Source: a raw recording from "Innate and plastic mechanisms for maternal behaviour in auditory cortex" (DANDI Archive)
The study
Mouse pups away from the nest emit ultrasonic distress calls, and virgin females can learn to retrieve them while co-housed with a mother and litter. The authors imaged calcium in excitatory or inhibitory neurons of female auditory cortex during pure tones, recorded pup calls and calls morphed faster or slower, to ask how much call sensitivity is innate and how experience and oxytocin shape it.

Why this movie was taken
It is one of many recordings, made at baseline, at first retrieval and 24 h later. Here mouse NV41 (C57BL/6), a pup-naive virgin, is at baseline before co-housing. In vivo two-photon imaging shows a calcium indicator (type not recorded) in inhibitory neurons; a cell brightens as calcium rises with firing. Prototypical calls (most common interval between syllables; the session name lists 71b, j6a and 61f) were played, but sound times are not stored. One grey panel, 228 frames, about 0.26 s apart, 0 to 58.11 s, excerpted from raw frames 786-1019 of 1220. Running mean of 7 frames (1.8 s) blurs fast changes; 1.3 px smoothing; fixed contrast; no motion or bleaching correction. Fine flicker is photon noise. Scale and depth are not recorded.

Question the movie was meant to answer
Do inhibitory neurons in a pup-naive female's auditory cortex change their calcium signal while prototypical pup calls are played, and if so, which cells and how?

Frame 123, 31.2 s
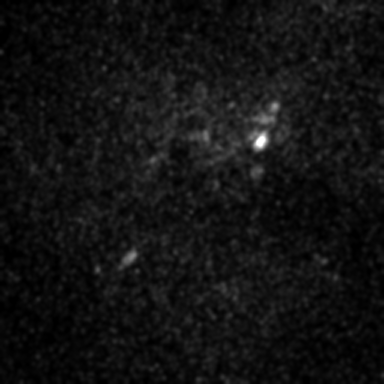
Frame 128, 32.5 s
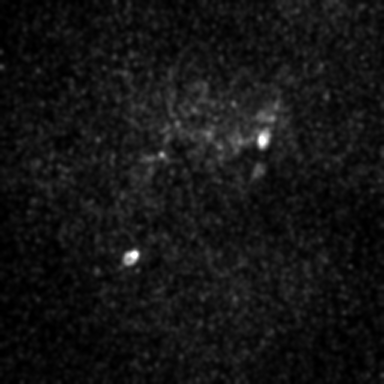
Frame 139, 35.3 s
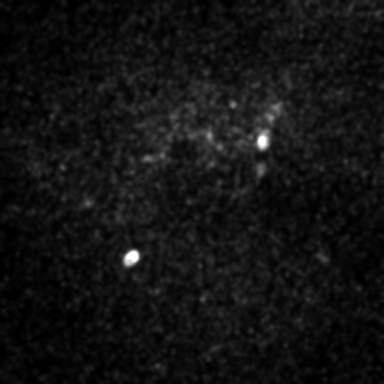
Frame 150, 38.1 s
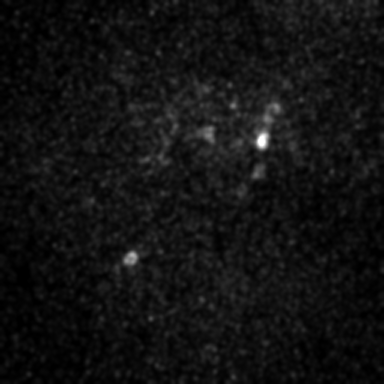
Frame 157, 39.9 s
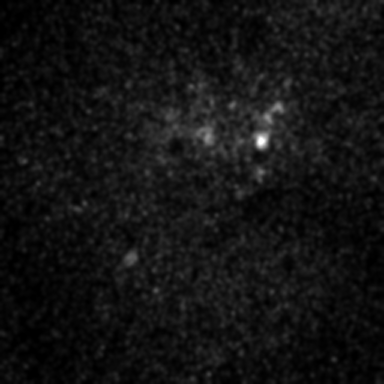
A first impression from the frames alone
A single interneuron soma has one large, seconds-long calcium event while no other resolved soma matches it. Seen: the soma climbs from its usual dim level at 31.2 s, saturates the display by about 34.8 s, dims in place with a dark centre at 36.4 and 38.1 s, and is back to its usual level by about 39.7 s. It occurs once in 58 s and outlasts the 1.8 s averaging. Established: repeated spiking produces somatic calcium rises that clear over seconds, and an indicator kept out of the nucleus leaves a dark centre. Inference: this is a prolonged burst in one sparsely active interneuron. Similar sections with a darker centre at 7.4 and 43.0 s are far dimmer, so lateral drift does not explain it. Whether it followed a call is unknown. A rare, long event does not look like a reliable response to every repeated call, but could be a response to one token, to a state change, or spontaneous.

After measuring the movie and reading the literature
One inhibitory neuron flares as the brain shifts
One inhibitory nerve cell in a mouse's hearing cortex brightened at least fourfold for about five seconds, once, just as the imaged tissue made its biggest jump; this is probably a real burst of activity, but a change in the imaged depth is not ruled out and the trigger is unknown.

What cannot be tested comes first. There is no structural channel, z-stack, sound timing or behaviour record, so no control here can exclude a depth change and no cause can be assigned.

The flare itself is seen. One soma, once in 58 s, rises from about 222 to at least 964 raw units above its surroundings and stays above half height for about 4.9 s. The display clips the peak, so fourfold is a minimum. Undoing the 7-frame mean does not shorten it, and there are no repeated frames; averaging and contrast could not have produced it. The excerpt covers 228 of 1220 frames, so 'rare' holds only for this clip.

The first reader missed that the flare begins at the largest tissue displacement in the clip, a level of motion reached in 4.1% of equal windows. Two cells dim and a process and a punctum appear alongside, so the focal plane probably changed too.

My first argument against an axial artefact, that the soma keeps the same picture, failed its control: a strongly blurred soma, or a plain ellipse, scores almost as high. The soma's area is also smaller in matched baseline windows (median 117 against 150-154), which an off-centre section could give. A regression on other cells had no power either.

What still favours calcium is timing. The soma goes on rising after displacement levels off, then falls from 920 to 621 while the left cell and the lateral position hardly change. When that cell was equally dim outside the event (7 frames), the soma stayed at 161-268. A second jump to a similar position brought nothing (162). Against this, the left cell recovers as the soma fades. Published work says cell bodies vary little over a few microns of depth. I put a real calcium rise at 78% and a mainly axial effect at 20%.

'Prolonged burst in one interneuron' is therefore a likely inference. Multi-second events occur in 6 of 20 regions here and in all 5 other movies, so the class is ordinary; this cell's repetition is untestable. Displacement-linked onset is not significant in any of the 5 other movies. Movement or arousal is the leading guess for the trigger, with a call response or spontaneous firing open.

Interneuron calcium rising with movement is known in visual cortex and movement-related inhibitory firing is described for auditory cortex. The source paper could not be opened. Nothing new is established; the useful point is a caution that uncorrected traces around jumps in this recording mix activity with plane change.

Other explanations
(a) Mainly an axial shift bringing the soma's middle into the plane, about 20%. For: synchronous displacement, two cells dimming, process and punctum appearing, smaller soma area at baseline. Against: soma falls while left cell and lateral position are nearly steady, no brightening at the second jump. (b) Given real calcium, the cause is untested: movement/arousal is the leading guess on timing alone (1 event; 4.1% coincidence); a response to one call and a spontaneous burst are both open, and a call could also cause the movement. (c) Lateral drift: rejected, the soma was tracked and background is flat. (d) Repeated frames: rejected. (e) Display clipping: hides the peak, does not make the event. (f) Process and punctum as this cell's neurites: possible, but they peak at different times (near 33 and 36-37 s, soma 34 s).

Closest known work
Nearest, PMC5030095 (opened): VIP, SST and PV interneurons in mouse visual cortex raise calcium with locomotion. Same: interneuron calcium tied to movement. Differs: visual cortex, running measured, populations. PMC6751373 (opened): auditory cortex; cites VIP activation and raised narrow-spiking (putative inhibitory) firing during movement. Same: area and cell class. Differs: electrophysiology and optogenetics, no pup calls. PMC7318612 (opened): locomotion shifts the focal plane and can fake bouton signals, while cell bodies vary little over a few microns. Same: the confound. Differs: visual cortex, structural marker available. PMC8387235 (opened): call responses in virgin auditory cortex grow during co-housing; photometry and single units. PMC4460767 (search only): VIP responses in visual and auditory cortex. Left as new: nothing established beyond one example event in this recording.

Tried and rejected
Soma-shape constancy as proof against defocus: withdrawn, the blur and plain-ellipse controls score as high. Regression on other ROIs: withdrawn, fails on the cells it should predict. Block-to-block image correlation as a plane index: modest change, noise-limited. Matching this cell to the other NV41 planes: candidates reach about 1.7x and 2.2x their median, match insecure. Event-minus-flank map for neurites: bright spots above the soma, but null windows give up to 14 spots too. Displacement-onset test: p 0.009 in the main movie, with 6 events that are not independent of the plane change, and not significant in 5 of 5 others.

